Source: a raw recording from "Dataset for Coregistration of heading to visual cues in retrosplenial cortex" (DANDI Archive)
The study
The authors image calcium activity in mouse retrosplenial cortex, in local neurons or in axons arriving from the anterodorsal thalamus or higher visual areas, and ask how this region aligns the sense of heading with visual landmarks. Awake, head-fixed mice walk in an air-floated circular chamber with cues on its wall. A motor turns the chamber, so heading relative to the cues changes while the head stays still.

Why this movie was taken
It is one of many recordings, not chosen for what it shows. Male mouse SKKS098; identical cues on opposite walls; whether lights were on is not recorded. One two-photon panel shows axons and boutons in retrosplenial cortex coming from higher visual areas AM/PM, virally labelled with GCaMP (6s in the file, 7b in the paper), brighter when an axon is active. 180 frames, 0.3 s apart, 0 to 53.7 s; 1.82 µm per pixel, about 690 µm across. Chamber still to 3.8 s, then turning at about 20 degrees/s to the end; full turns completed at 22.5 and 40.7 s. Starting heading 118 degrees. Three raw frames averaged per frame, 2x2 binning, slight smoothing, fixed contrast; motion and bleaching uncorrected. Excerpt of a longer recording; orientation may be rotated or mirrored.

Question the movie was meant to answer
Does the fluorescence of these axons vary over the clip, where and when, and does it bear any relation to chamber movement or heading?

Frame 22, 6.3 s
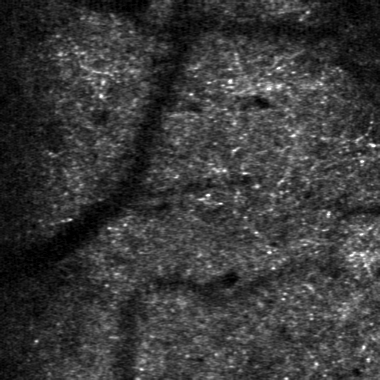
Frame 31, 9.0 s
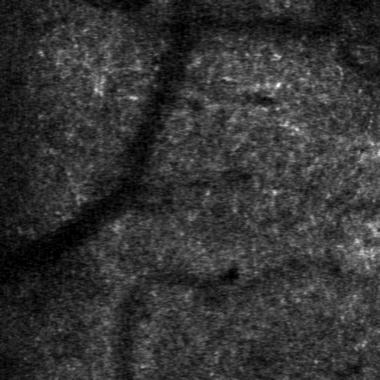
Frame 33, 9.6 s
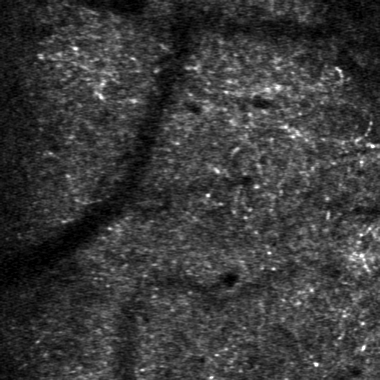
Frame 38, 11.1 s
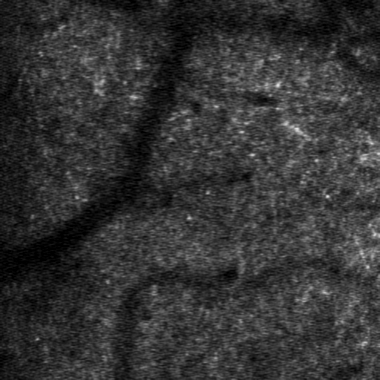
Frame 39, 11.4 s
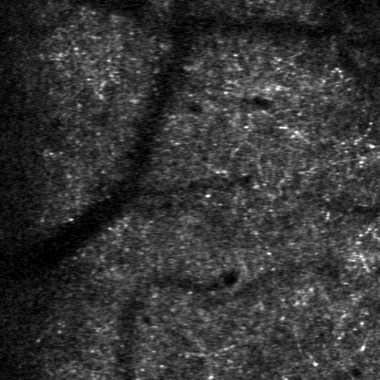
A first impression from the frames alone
One bouton pair is bright at about 190 to 225 degrees in all three turns, as a once-per-turn signal would be. The notes rejected a fixed preference because the pair's onset differed between turns. Viewed over the whole movie, the pair is bright at 12.0 to 15.3 s, 32.1 to 35.1 s and 50.4 to 53.7 s, which all include about 190 to 225 degrees of turn. It is weaker around 280 degrees in turns one and two (18.3 and 36.6 s), and through the opposite view near 10 to 45 degrees in turns two and three. A lone bouton nearby stays visible across most of these changes, which argues against a simple loss of focus. Identical opposite cues should give two peaks per turn, so a single broad peak would suggest a heading-like signal, or some feature that breaks the symmetry of the chamber. The tuning is not clean: the pair was already bright from about 50 degrees in turn one, flickered in turn three and was moderate near 0 degrees at 40.8 to 41.4 s.

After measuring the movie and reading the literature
Bouton pair's once-per-turn signal does not hold up
Two neighbouring nerve-fibre swellings do brighten near the same chamber angle in three of three turns, but they also brighten at other angles, about as many boutons pass that test as chance predicts, and a once-per-turn rhythm does not predict turns it was not fitted to.

The decisive tests cannot be run: more turns, known lights-off periods and walking traces are not supplied. Those that can be run came out against the claim, with limited power.

Axons from visual areas AM/PM were imaged in retrosplenial cortex while a chamber with identical opposite cues turned. A visual signal should peak twice per turn, a heading signal once. The first reader proposed one pair that peaked once.

Seen: the pair is a genuine structure whose halves co-vary (r 0.88). It is dim until about 6 s, when the image was also differently focused, then active. At 190-225 degrees of turn it is bright in 3 of 3 turns (108, 124, 113) against 87 for focused frames. At the opposite view it is 52, 76 and 96, so low in only two of three. It has nine smoothed peaks, including headings near 72, 137, 176 and 256. Focus dips dim everything briefly but do not explain the large peaks (in-focus r 0.18). Clipping in 21% of frames flattens the tops.

Tested: a once-per-turn model fitted to two turns does not predict the third (R2 -0.03; -0.07 to -0.10 with other settings, p 0.38). On the reader's criterion of being high at one angle in every turn, 13 of 300 boutons reach p 0.05, where chance gives 15. Turn-to-turn consistency is at the 52nd percentile. The same fit finds two-peaked boutons here and in the same mouse's other recording.

Against my reading: in-sample, one-fold beats two-fold (0.23 against 0.11), turns 2 and 3 agree (r 0.63), the pair's own uncorrected p is 0.041 to 0.068, and it co-varies with five right-side boutons that lean one-fold, though these were picked for that lean. Two-fold is not established for the pair either (p 0.22-0.32). An injected signal of about the fitted size is detected only 61% of the time, so a weak one-fold component survives.

In the same-mouse movie the pair is not visible (0 of 1), but the plane may differ.

Inferred: irregular bouts overlapped one angle in under three turns, noticed afterwards. Cause is untested. The claim concerns this one pair only. The paper already reports two-peaked average tuning for these axons, and nothing here adds to it.

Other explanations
1. Weak one-fold signal shared with nearby boutons, or a chamber asymmetry, about 14%. For: in-sample fit, turn 2-3 agreement, and r 0.54 with five right-side boutons favouring headings 282-321. Against: those five were chosen for that property; 21 of 300 boutons pass one-fold at p 0.05 where 15 are expected (boutons not independent); the pair itself fails.
2. Noisy two-per-turn cue response with unequal peaks, about 10%. For: 42 of 300 boutons pass two-fold at p 0.05, so cue-like signals exist here; the ratio to the lone bouton favours two-fold (0.17 against 0.00). Against: pair's two-fold p is 0.22-0.32 and in-sample fit is worse than one-fold.
3. Focus or motion alone, about 6%. For: real dips next to troughs. Against: in-focus r 0.18.
4. Walking, arousal or whisking bouts: untested, no behaviour trace supplied; not separable from the leading explanation. Population mean correlates with the pair at 0.28.

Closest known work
PMC10082791 (opened, passages): nearest; same data and question, AM/PM axons bimodal with symmetric cues on average. Nothing is left as new here, except an untested possibility of weakly one-peaked axons.
PMC7064342 (opened, passages): V1 boutons in retrosplenial cortex are landmark-tuned. Differs: V1, virtual linear track.
PMC9761682 (opened, passages): rat retrosplenial neurons mirror environment symmetry. Differs: recorded neurons, free movement.
PMC11399390, PMC10932540 (abstract openings only, not opened): postrhinal/retrosplenial symmetry coding; thalamic and retrosplenial head direction.

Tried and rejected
Tests needed and not possible: many more turns; known lights-off periods; walking and pupil traces; same pair in a second recording at matched depth; chamber inspection. Tests run against the claim: held-out turns, raw, residual and ratio; three focus thresholds, per-turn offsets, surrogates, count over 300 boutons and injection power. Positive control: the held-out fit finds two-per-turn boutons here (R2 0.46, 0.40, 0.35) and in 593 (0.61, 0.57, 0.50). Rejected: focus as sole cause; the pair as mere noise. Corrected on checking: earlier comparison to the whole-clip mean of 76 included the dim start; 87 is fairer. Highlighted windows in a check used absolute heading and were wrong; a check failed. Averaging three frames and 2x2 binning cannot create an 18 s rhythm (inference), but display clipping flattens peaks, uncorrected z-motion deepens troughs, and the excerpt's 2.6 turns limit every test.

